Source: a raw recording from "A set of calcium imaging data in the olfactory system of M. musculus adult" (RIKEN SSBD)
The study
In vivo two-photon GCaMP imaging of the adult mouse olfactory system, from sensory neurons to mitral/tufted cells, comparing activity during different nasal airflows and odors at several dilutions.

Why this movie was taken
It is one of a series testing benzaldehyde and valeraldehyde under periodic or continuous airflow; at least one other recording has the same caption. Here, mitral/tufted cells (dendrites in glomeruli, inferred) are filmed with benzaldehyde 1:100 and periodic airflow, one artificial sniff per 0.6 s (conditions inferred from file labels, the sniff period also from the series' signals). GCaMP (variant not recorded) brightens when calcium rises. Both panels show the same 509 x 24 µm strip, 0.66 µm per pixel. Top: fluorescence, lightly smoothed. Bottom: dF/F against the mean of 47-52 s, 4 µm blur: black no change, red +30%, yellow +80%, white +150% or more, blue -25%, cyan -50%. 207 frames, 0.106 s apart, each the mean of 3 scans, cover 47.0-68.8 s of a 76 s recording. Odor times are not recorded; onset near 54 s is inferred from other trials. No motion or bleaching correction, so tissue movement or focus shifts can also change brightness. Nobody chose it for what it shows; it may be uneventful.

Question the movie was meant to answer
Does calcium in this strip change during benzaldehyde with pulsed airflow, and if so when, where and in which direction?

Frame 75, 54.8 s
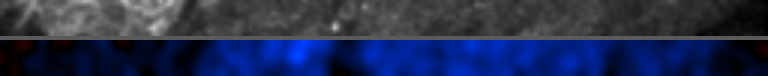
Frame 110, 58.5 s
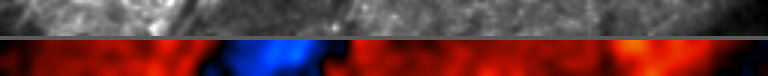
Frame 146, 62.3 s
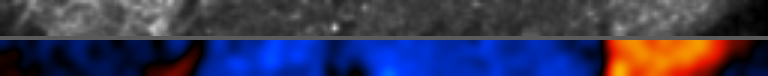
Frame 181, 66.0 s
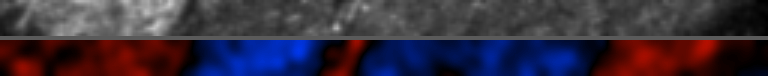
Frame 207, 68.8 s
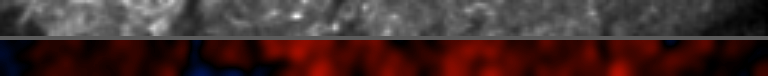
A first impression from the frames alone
A strongly excited glomerulus falls below its pre-odor floor and nearly stops following sniffs. The neighbour goes from 75-80% sniff peaks at 60.4 s to 25-30% below its mean by 61.4 s, keeping only a faint ripple although the airflow presumably continues. Its peaks then climb back cycle by cycle over about 5 s, while its troughs stay low for longer. Losing the ripple as well as the level suggests that sniff-driven gain is suppressed. Candidates are adapted sensory neurons, presynaptic inhibition of axon terminals, afterhyperpolarization and lingering periglomerular inhibition. Pre-odor tuft calcium would then include substantial airflow-driven activity that odor can temporarily remove.

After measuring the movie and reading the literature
After odor, smell-relay cells briefly follow sniffs weakly
After six seconds of benzaldehyde, one strongly excited cluster in the mouse smell centre drops below its resting brightness, responds about 70% less to each artificial sniff of air, and regains most of the sniff response over roughly six seconds; the cause was not tested.

What could not be tested comes first. These files hold no airflow record, no sensory-axon signal, no drug and apparently one animal, so the cause below is inference.

Before odor, the large central glomerulus brightens with each 0.6 s artificial sniff, about 0.59 dF/F from trough to peak once display gamma is undone. Benzaldehyde excites it to about +1.8. When the response ends near 61 s it does not return to rest: one second later its mean is -0.41 and its ripple 0.17, under a third of normal, with troughs at -0.50 against -0.30 before. Ripple recovers almost fully in six seconds, troughs more slowly. The observation is real, apart from 'nearly stops': a ripple at about the usual phase remains. On the colour scale the fall is from 0.77 to -0.25. Scan averaging, saturation and lateral movement do not explain it. A small axial shift is not excluded: after benzaldehyde the fine structure matches pre-odor troughs at 0.88 rather than 0.97-0.98.

The level falls in 5 of 5 movies and the ripple in 4 of 4 with pulsed air. Valeraldehyde dips are shallower and hardly recover. Under continuous air the level still falls to -0.32, so steady drive is lost too. Over all four glomeruli, 14 of 20 cases dip and 6 do not.

Weaker airflow is unlikely. After valeraldehyde the 'dimmed' glomerulus follows sniffs better than before while the central one is depressed, and a weak strip by the vessel keeps 94% and 73% of its ripple after benzaldehyde.

The reader's 'suppressed gain' needs trimming. In the central glomerulus ripple and level recover together (r 0.90-0.99 per trial), so the two losses may be one fact seen twice. The shared line is only approximate between odors and weak in the left and right glomeruli (R2 0.47 and 0.46).

I favour reduced excitatory input, by sensory-neuron adaptation or reduced release (about 50%). Lingering local inhibition is the main rival (about 27%), because the dimmed glomerulus, suppressed during benzaldehyde, recovers in step. Its dip without strong excitation also speaks against afterhyperpolarization and simple fatigue.

The source paper was not readable. The nearest opened paper reports calcium suppression with lower glutamate, partly attributed to adapted input; habituation and airflow-driven resting activity are also published. What I did not find is the cycle-by-cycle loss and return of the clean-air response after odor. It is a repeatable example of a familiar kind, in one field.

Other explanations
1) Lingering local inhibition (periglomerular, short-axon): about 27%. For: the dimmed glomerulus is already suppressed during benzaldehyde and recovers in step with central (-0.38 and -0.41; tau 5.3 and 4.1 s). Against a bulb-wide form: with valeraldehyde central falls and dimmed does not (2 of 2). GABA-B inhibition of axon terminals is counted under reduced input and cannot be separated from adaptation.
2) Inhibition by the still-active right glomerulus, or residual benzaldehyde: about 10%. For: right stays above baseline for over 6 s in 2 of 2 periodic benzaldehyde trials. Against: in Bz_57 right is at -0.02 by 4 s while central is -0.22; after valeraldehyde both undershoot.
3) Airflow weakens after offset: about 5%. For: left, dimmed and central ripples all drop after benzaldehyde, left to about a quarter (0.11 to 0.03). Against: the strip at x 160-200 keeps 94% of its ripple in Bz_58 and 73% in Bz_59, though it is weak (0.11) and may mix signals; dimmed ripple after valeraldehyde is 0.36-0.40 against 0.28-0.29 before; the dip occurs with continuous air. No flow record.
4) Intrinsic afterhyperpolarization: about 4%. Against: dimmed falls without strong excitation; seconds-long recovery.
5) Focus, motion, bleaching or background: about 4%. Against: glomerulus-sharp, odor-specific, recovers. For: reduced structure match after benzaldehyde; axial shift cannot be measured.
6) Indicator nonlinearity at low calcium may add to ripple loss: ripple divided by brightness also falls, 0.58 to 0.29. Not excluded.

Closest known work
NEAREST: PMC8059884 (opened, passages): glutamate and calcium imaged together in mitral/tufted glomeruli. Same: calcium falls below baseline, usually with glutamate, attributed to adapted sensory input, receptor inhibition or reduced tufted-cell drive. Differs: suppression measured from odor onset to 0.5 s after offset. Left as new, in what I read: the cycle-by-cycle loss and return of the clean-air sniff response after an excitatory odor, seen in one glomerulus.
PMC4585128 (opened, passages): 30 s odor lowers later glomerular responses, attributed to sensory-neuron adaptation. Differs: recovery over minutes; tests odor, not air.
PMC13116878 (opened, passages): basal glomerular activity partly airflow-driven, allowing graded decreases. Differs: awake; no post-odor dip in the passages.
PMC6597857 (opened, passages): artificial inhalation; some tufted cells respond to clean air, suppression seen. Differs: 0.25 Hz; clean air analysed after odor clearance.
PMC6397952 (opened, passages): cells signalling falls in concentration. Differs: spikes, odor steps.
PMC3610170 (opened, passages): habituating sniff-linked glomerular signals; no such dip in the passages.
PMC11908152 (opened for offset terms): no match.
PMC7335155 (opened, passages): antagonism in sensory neurons; only references matched.
PMC4463813 (not opened): mitral afterhyperpolarization.

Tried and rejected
Lateral drift, saturation, colour-scale or offset effect (sign kept, size smaller), field-wide light loss (dimmed glomerulus does not fall after valeraldehyde, 2 of 2). Raw processing: each frame averages three scans, which trims a 0.6 s ripple to about 95% throughout, so it cannot create the drop; one baseline for the whole trial cannot create it either. The excerpt ends at 68.8 s of 76 s and hides full recovery; the strip is one optical plane, so axial movement is not excluded. Sniff-locked tissue motion failed as an airflow gauge (0.005-0.04 µm). The dark edge was unusable as background: it takes in signal from the right glomerulus. A separate gain mechanism is unneeded, since ripple tracks level in the central glomerulus. The 1.2 s window separates periods poorly (0.5-0.7 s give 0.15-0.17); preserved phase supports sniff locking.

